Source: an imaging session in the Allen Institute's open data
# A sprinting mouse's eye movements keep changing which cortical cells answer a picture

This mouse worked to a rhythm. About every seven seconds it sprinted, braked and usually licked. As a sprint began, its eye jumped sideways, then slid slowly back. A picture that stayed fixed on the screen therefore kept moving across the retina.

The excitatory cells in the upper layers of its primary visual cortex followed that movement closely. Eye position explained more of their flash-to-flash variation than running speed, pupil size or elapsed time. A shift the size of one eye jump changed their favourite pictures more than half an hour did. After a jump, an unchanged picture drew nearly as much activity as a different picture. Yet the mouse, whose job was to report changes of picture, did not report these.

All measurements come from one session in one mouse. Results from other work and guesses are marked as such.

## The circuit and the task

Layer 2/3 of primary visual cortex takes input from layer 4 and passes it to higher visual areas. Its excitatory cells are known to respond to particular patterns in small patches of the retinal image, and to weaken when a stimulus repeats. That weakening, called adaptation, could serve as a short memory: if repeats draw little activity, a surge means that something changed (Hu and colleagues, 2021, PLoS Computational Biology).

The Allen Institute imaged 555 excitatory cells, 175 µm deep in a field of about 350 by 400 µm, in a five-month-old female. The cells carried the slow calcium indicator GCaMP6s. "Activity" here means firing estimated from that signal, with the glow of the surrounding tissue removed; the exact size of a rise or fall depends on that estimate. A "readout" is a weighted sum of cells, tested on trials it was not fitted to.

The head-fixed mouse stood on a running disc. One of eight natural pictures flashed for a quarter of a second every three quarters of a second, and licking when the picture changed earned water. A few flashes were omitted. The mouse had trained on other pictures, and this was its third session with these. For 49 minutes it caught 150 of 169 changes, with a median delay of 0.38 s, and licked on 8 of 25 sham changes. Licking early postponed the next change, and 63% of its trials ended that way. Then it quit and ignored all 55 changes in the last 11 minutes.

The cells' basic behaviour was ordinary. Activity rose 50 to 80 ms after a flash began and peaked by 150 ms. At least one picture drove 345 cells (62%), and 179 of those were driven by just one. Many responses were faint, so stricter or looser measures put the driven share between about 40% and 90%. Omitted flashes drew no population burst.

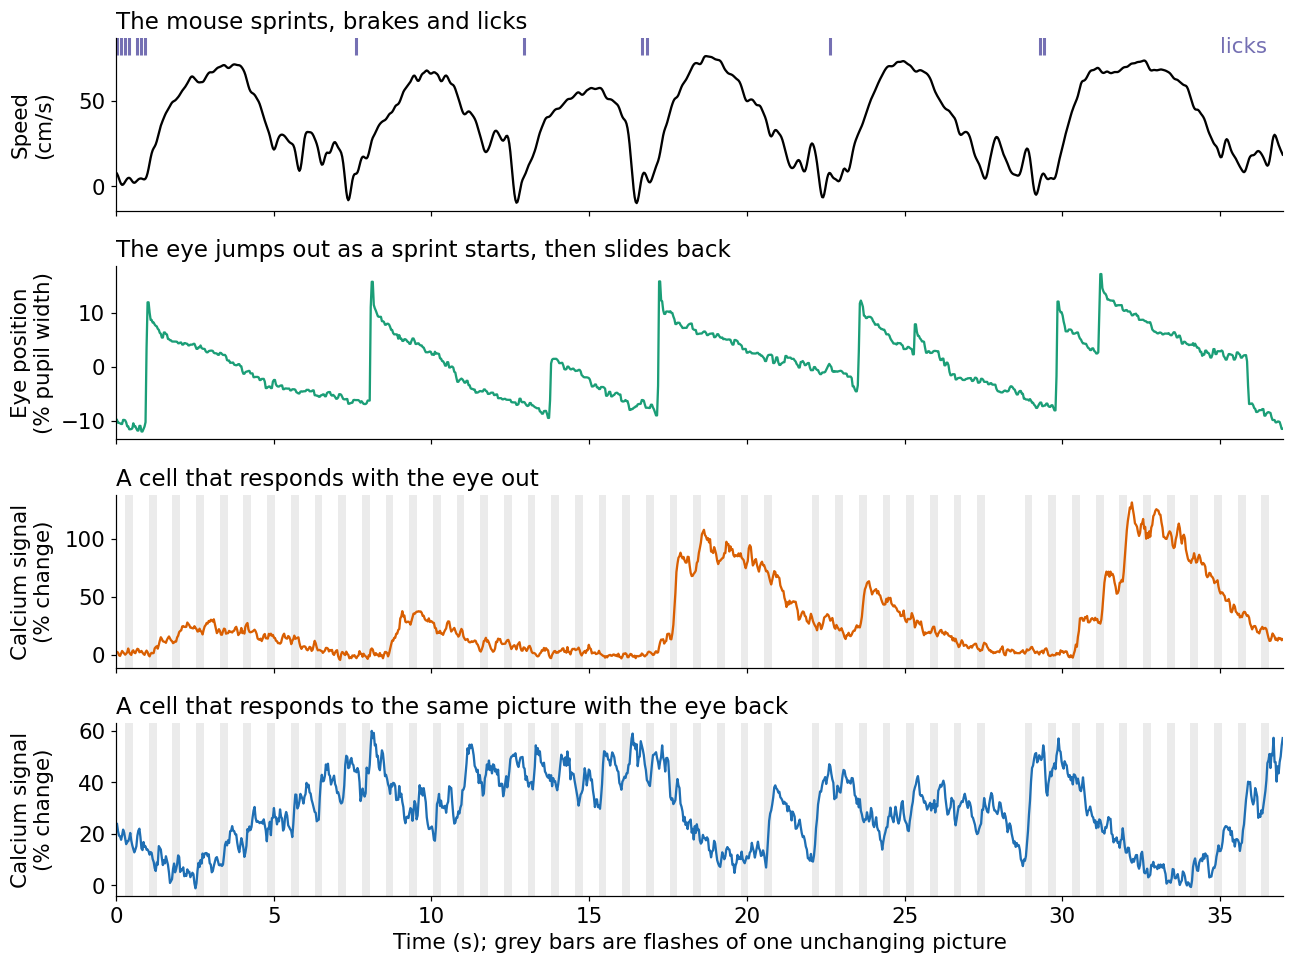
The figure shows the mouse's routine and two cells that take turns answering the same picture. While working, the mouse made 372 sprints, with a median peak of 51 cm/s, and 594 rapid eye movements, or saccades. Of these saccades, 81% went in one direction, which I will call "out". Outward saccades were tied to the routine: 87% came within two seconds of the end of licking, a window covering only 30% of the time. A typical one moved the pupil by 15% of its own width. Spontaneous saccades in head-fixed mice are known to accompany attempted head turns (Zahler and colleagues, 2021, eLife), so these may be part of the body's push-off.

## 1. Eye position shapes which cells answer a picture

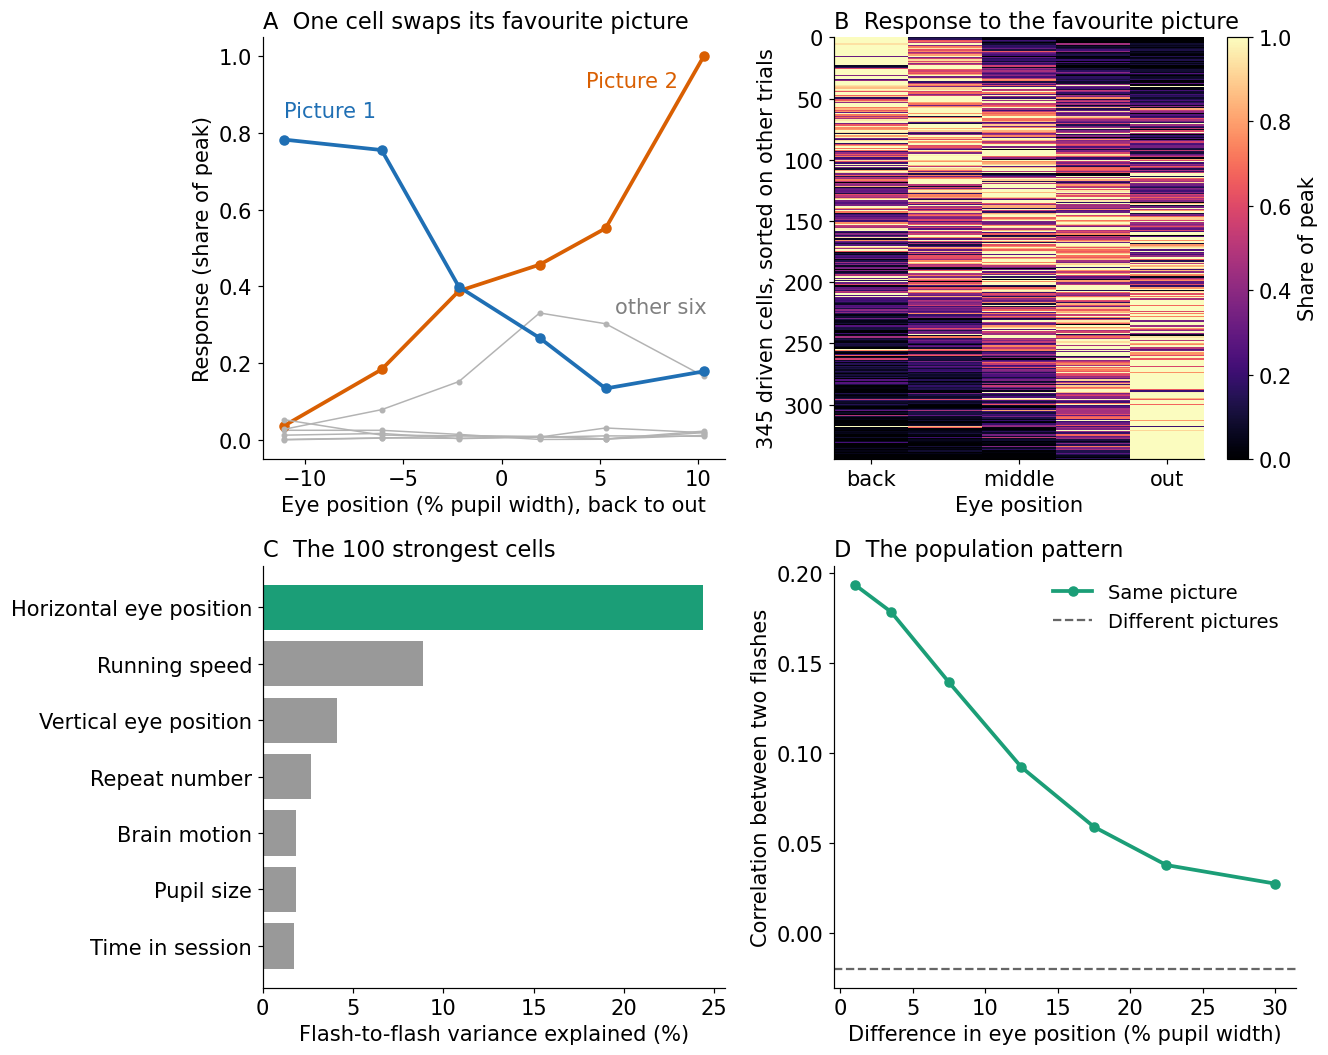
In 150 of the 345 driven cells (43%), the response to the favourite picture depended on horizontal eye position. This held after allowing for running, licking, pupil size and time since the last saccade. Only 10 cells met the same standard when the eye record was shifted in time. Of the 150, 102 preferred the eye out and 48 preferred it back (panel B shows all driven cells).

The effect was large. Between the outer and inner thirds of the eye's range, which lie about one saccade apart, the median driven cell's response differed three- to fourfold. Between early and late in the work it differed less than twofold. In the 100 most strongly driven cells, eye position predicted on average 24% of the flash-to-flash variance. Running speed predicted 9%, and pupil size and brain motion only a few percent each (panel C). Across all driven cells, eye position predicted 13% and speed 4%.

Two mechanisms could do this. A signal about eye position or arousal could turn each cell up or down, in which case it should act alike on every picture. Or the eye could simply carry different parts of the picture onto the cell's patch of retina, in which case each picture should have its own effect.

The cells favour the second, although their patches of retina were not mapped. In 166 cells driven by at least two pictures, the effect of eye position repeated well across separate trials of one picture (correlation 0.90). It barely carried over to the cell's other picture (0.07). The cell in panel A loses one picture and gains another as the eye moves out. This dependence on the picture also argues against movement of the brain under the microscope as the cause.

The population tracked the eye well enough to report its position. For a given picture, a readout of single flashes matched measured eye position with a correlation of 0.89. Applied to other pictures, the same readout reached only 0.25. Part of what looks like noise in these cells is probably an accurate response to a displaced image. A preprint on marmoset visual cortex reaches a similar conclusion for fixational eye movements (Ressmeyer and colleagues, 2026).

## 2. Preferences survive half an hour better than they survive a saccade

Among the 100 strongest cells, 97 had the same favourite picture in two interleaved sets of trials. Between the first and last thirds of the working period, 33 minutes apart, 87 kept their favourite. Between the two ends of the eye's range, only 61 did. Across all driven cells, which include many noisy ones, the corresponding shares were 75%, 63% and 39%.

The population pattern behaved the same way. Two flashes of one picture gave patterns correlated at 0.19 when the eye was in the same place, and 0.09 when it differed by a little less than a typical saccade (panel D above). A readout of picture identity fitted at one end of the eye's range was 99% correct there and 81% correct at the other end. One fitted to the first 16 minutes was still 97% correct in the last 16 minutes of work.

Some slow change remained. With eye position matched, pattern similarity fell from 0.22 for flashes minutes apart to about 0.15 for flashes over half an hour apart. That could be plasticity for these fairly new pictures. But the tissue also crept about 23 µm sideways during the work, and a matching creep in depth could produce the same decline. The simplest account is that each cell has a largely fixed preference for a pattern on the retina, and its "favourite picture" is whichever currently supplies it.

## 3. After a saccade, a repeat draws nearly as much activity as a change

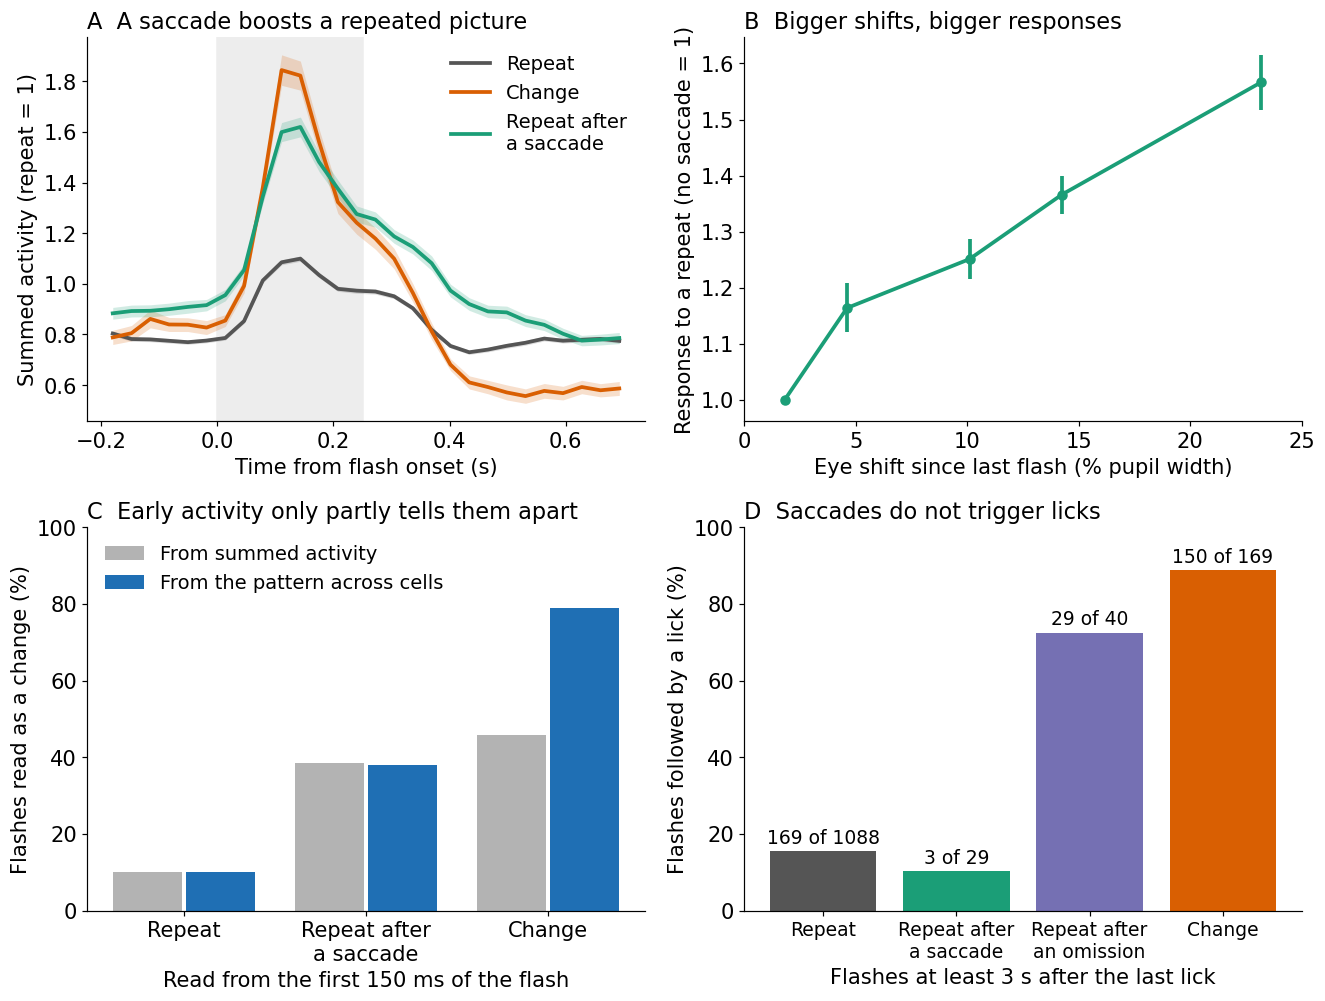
A change of picture raised the summed response 43% above that to an ordinary repeat. When a saccade fell in the grey gap before a repeat, the response rose 38%, although the picture was the same (panel A). Real changes gave a sharper early peak, but the totals were close. After allowing for running, pupil size, brain motion and eye position, the rises were 40% and 31%. Some pictures drive this patch better from where the eye landed, and allowing for that picture by picture left a rise of 22% after a saccade.

The boost grew with the distance the eye had moved, reaching 56% for the largest shifts (panel B). It followed saccades in either direction, and appeared when running speed was steady. It was gone by the next flash, which was only 3% above normal.

It probably has two sources. The first is a burst that needs no picture. During the blank grey periods before and after the task, 95 saccades raised activity by 39% and excited roughly 100 cells, where about 6 would be expected by chance. The same burst, spilling into the next flash, would supply about half of the boost. Accordingly, the boost was 46% when the saccade came just before the flash and 26% when it came nearly half a second earlier.

Mouse visual cortex is known to receive a non-visual saccade signal from the pulvinar, a nucleus of the thalamus (Miura and Scanziani, 2022, Nature). This session cannot confirm that source. On grey, the burst was 16% when running speed stayed steady and 48% when it changed, so body movement probably contributes, as may the edges of the screen.

The second source may be release from adaptation. At matched eye position, driven cells raised their response to their own favourite picture by 29% after a saccade, against 45% when that picture arrived as a real change. This gain depended little on how recent the saccade was. If adaptation belongs to the inputs serving a particular piece of retina, moving the picture would bring rested inputs into play, much as replacing it does.

## 4. The mouse does not mistake the surge for a change

If the mouse licked whenever this layer surged, saccades would often fool it. A threshold on summed activity, set to pass 10% of ordinary repeats, passed 41% of changes and 33% of repeats after a saccade. The mouse, however, licked after only 10 of 266 such repeats. About 18 licks would be expected from ordinary repeats at the same delay since its last lick.

Timing offers it a simple protection. Changes never came within three seconds of a lick, and about nine in ten of these repeats did. My guess is that the routine puts the eye movement where it costs least. But even at longer delays, when a change was possible, the mouse licked after only 3 of 29 such repeats, no more often than after ordinary ones (panel D above).

Omissions did fool it. The flash after an omission drew a smaller boost, 18%, yet prompted a lick 37 times out of 84, against about 8 expected. When a change was possible, it did so 29 times out of 40. Licking after omissions is known from this task and has been attributed to recovery from adaptation (Hu and colleagues, 2021). Here the size of the surge did not rank these events as the mouse did. Nor did it reliably distinguish the changes the working mouse caught from the few it missed.

The pattern across cells held more. A readout fitted only to changes and ordinary repeats, again passing 10% of repeats, caught 81% of changes and was fooled by 25% of repeats after a saccade. But it was partly reading the mouse's own response, for it also flagged up to half of the ordinary repeats at which the mouse licked by mistake. The mouse began braking about a tenth of a second into a change. Limited to the first 150 ms, the readout still caught 79% of changes but was fooled by 38% of repeats after a saccade, as often as summed activity was (panel C above). The early visual response thus only partly separates a moved picture from a new one.

## 5. Ten well-chosen cells can name the picture

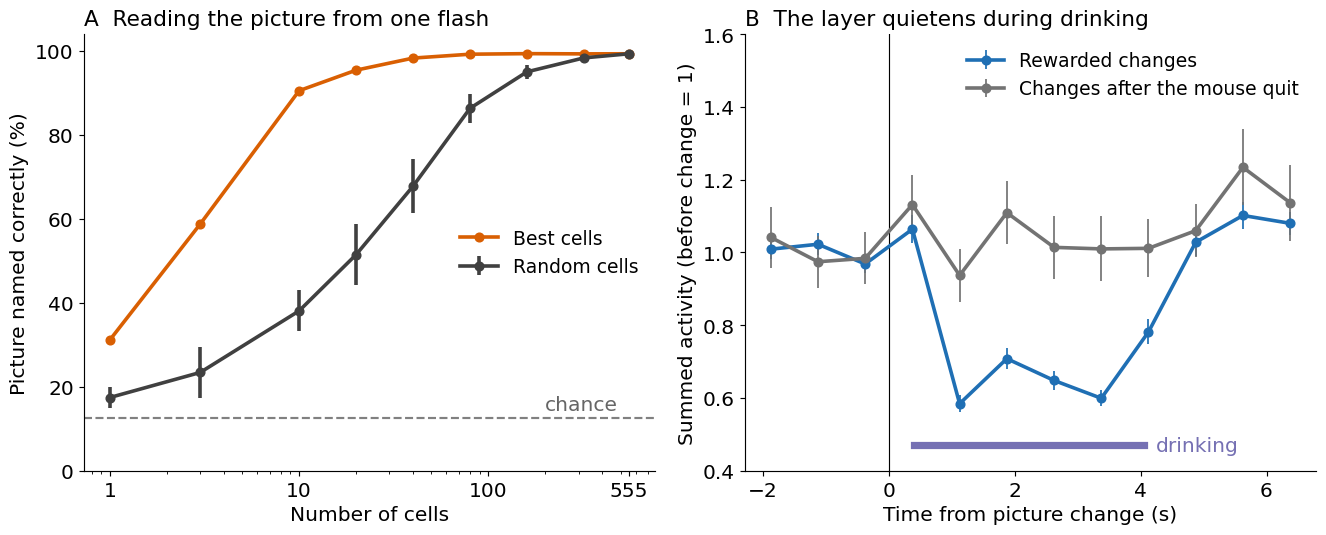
From a single flash, the full population identified the picture 99% of the time, against 12% with shuffled labels. Ten random cells reached 38%, 40 reached 68%, and 160 reached 95%. The ten best cells, chosen on separate trials, reached 90% (panel A). For seven of the eight pictures, the ten strongest responders supplied about half or more of all the evoked activity.

Other quantities needed more cells. Forty random cells gave eye position with a correlation of 0.57. They captured 21% of the variance in running speed, compared with 66% for the whole population.

A code this concentrated is what one expects if each cell fires strongly only when a picture closely fits its preferred pattern, with inhibition holding down weaker fits. The indicator probably exaggerates the concentration, because it favours bursts over single spikes.

This patch's drive was a poor guide to what the mouse could detect. Changes to the two pictures that drove it least were caught 35 times out of 42. Changes to one of the two that drove it most were caught least often, 14 times out of 20. The mouse presumably draws on much more of the picture than this patch sees.

## 6. The layer quietens while the mouse drinks

Between 0.75 and 3 s after a rewarded change, summed activity fell 35%, to about its level in front of a blank screen, although the pictures kept flashing. Activity fell in 196 cells and rose in 40. It recovered as drinking ended, after about four seconds (panel B above).

This dip could be mistaken for adaptation to the picture that had just appeared. But it was absent after the 20 changes missed during work, and after the 55 ignored at the end. Brief unrewarded licks did not produce it either. It was deeper in the grey gaps (44%) than during the flashes (24%). It survived allowance for speed and eye position, and the fall in the gaps was the same whether licking moved the brain little or much.

The cells lost more than background activity, for their responses to their favourite pictures also shrank by about a quarter. Picture identity nonetheless remained 99% readable. A withdrawal of movement-related or arousal input is a plausible cause, since the mouse slowed and its pupil had narrowed by 8% by the end of drinking. Simple stillness late in the session lowered activity in the gaps about half as much. This session cannot divide the rest among reward, sustained licking and arousal.

## 7. Responses weaken at rest but do not grow with speed

Running is well known to strengthen responses in mouse visual cortex (Niell and Stryker, 2010). During work, faster running did not. Leaving aside drinking and saccades, summed activity during flashes was 11% lower above 35 cm/s than below 15 cm/s. That was a fall in background activity: at matched eye position, responses to favourite pictures differed by only 3%. Allowing for eye position, 19 cells became more active with speed and 54 less. Pupil width differed by only 4% between those speeds.

After the mouse quit, it alternated between rest and short running bouts, and the familiar effect appeared. Responses during running were twice those at rest, even with the eye well open, and the pupil was 31% wider. Most of the difference was a loss at rest. Responses to favourite pictures fell to about half their working level, and running brought them back to a little above it.

This rests on fewer than a hundred running flashes, and it compares running with rest, where the earlier comparison was fast with slow. My guess is that the gain follows the switch into an aroused state and is already high in an alert, working animal. Disinhibition through VIP interneurons is one proposed route, but no interneurons were recorded here.

Quitting did not abolish the change response. A change drew 1.35 times the response to the preceding flash, compared with 1.46 during work, a difference within the uncertainty. The change readout fitted during work did transfer poorly, however, so the pattern depended on the animal's state or actions. Picture identity stayed 99% readable during running and fell to 85% at rest. The eyelids narrowed in this period and the pupil was often hidden, so some of that loss may begin at the eye.

## What this circuit appears to do

In this mouse, layer 2/3 gave a sparse, fairly stable report of the image on the retina. It surged when the picture changed, and also when the eye jumped. Its total output said little about whether the screen or the eye had caused the surge, and its early pattern told them apart only in part. The mouse could also have drawn on other parts of the picture, on a copy of its own movement command, or on the timing of its routine. Swapping pictures deliberately just after saccades, at times when the mouse expects a change, would help to show which it uses.

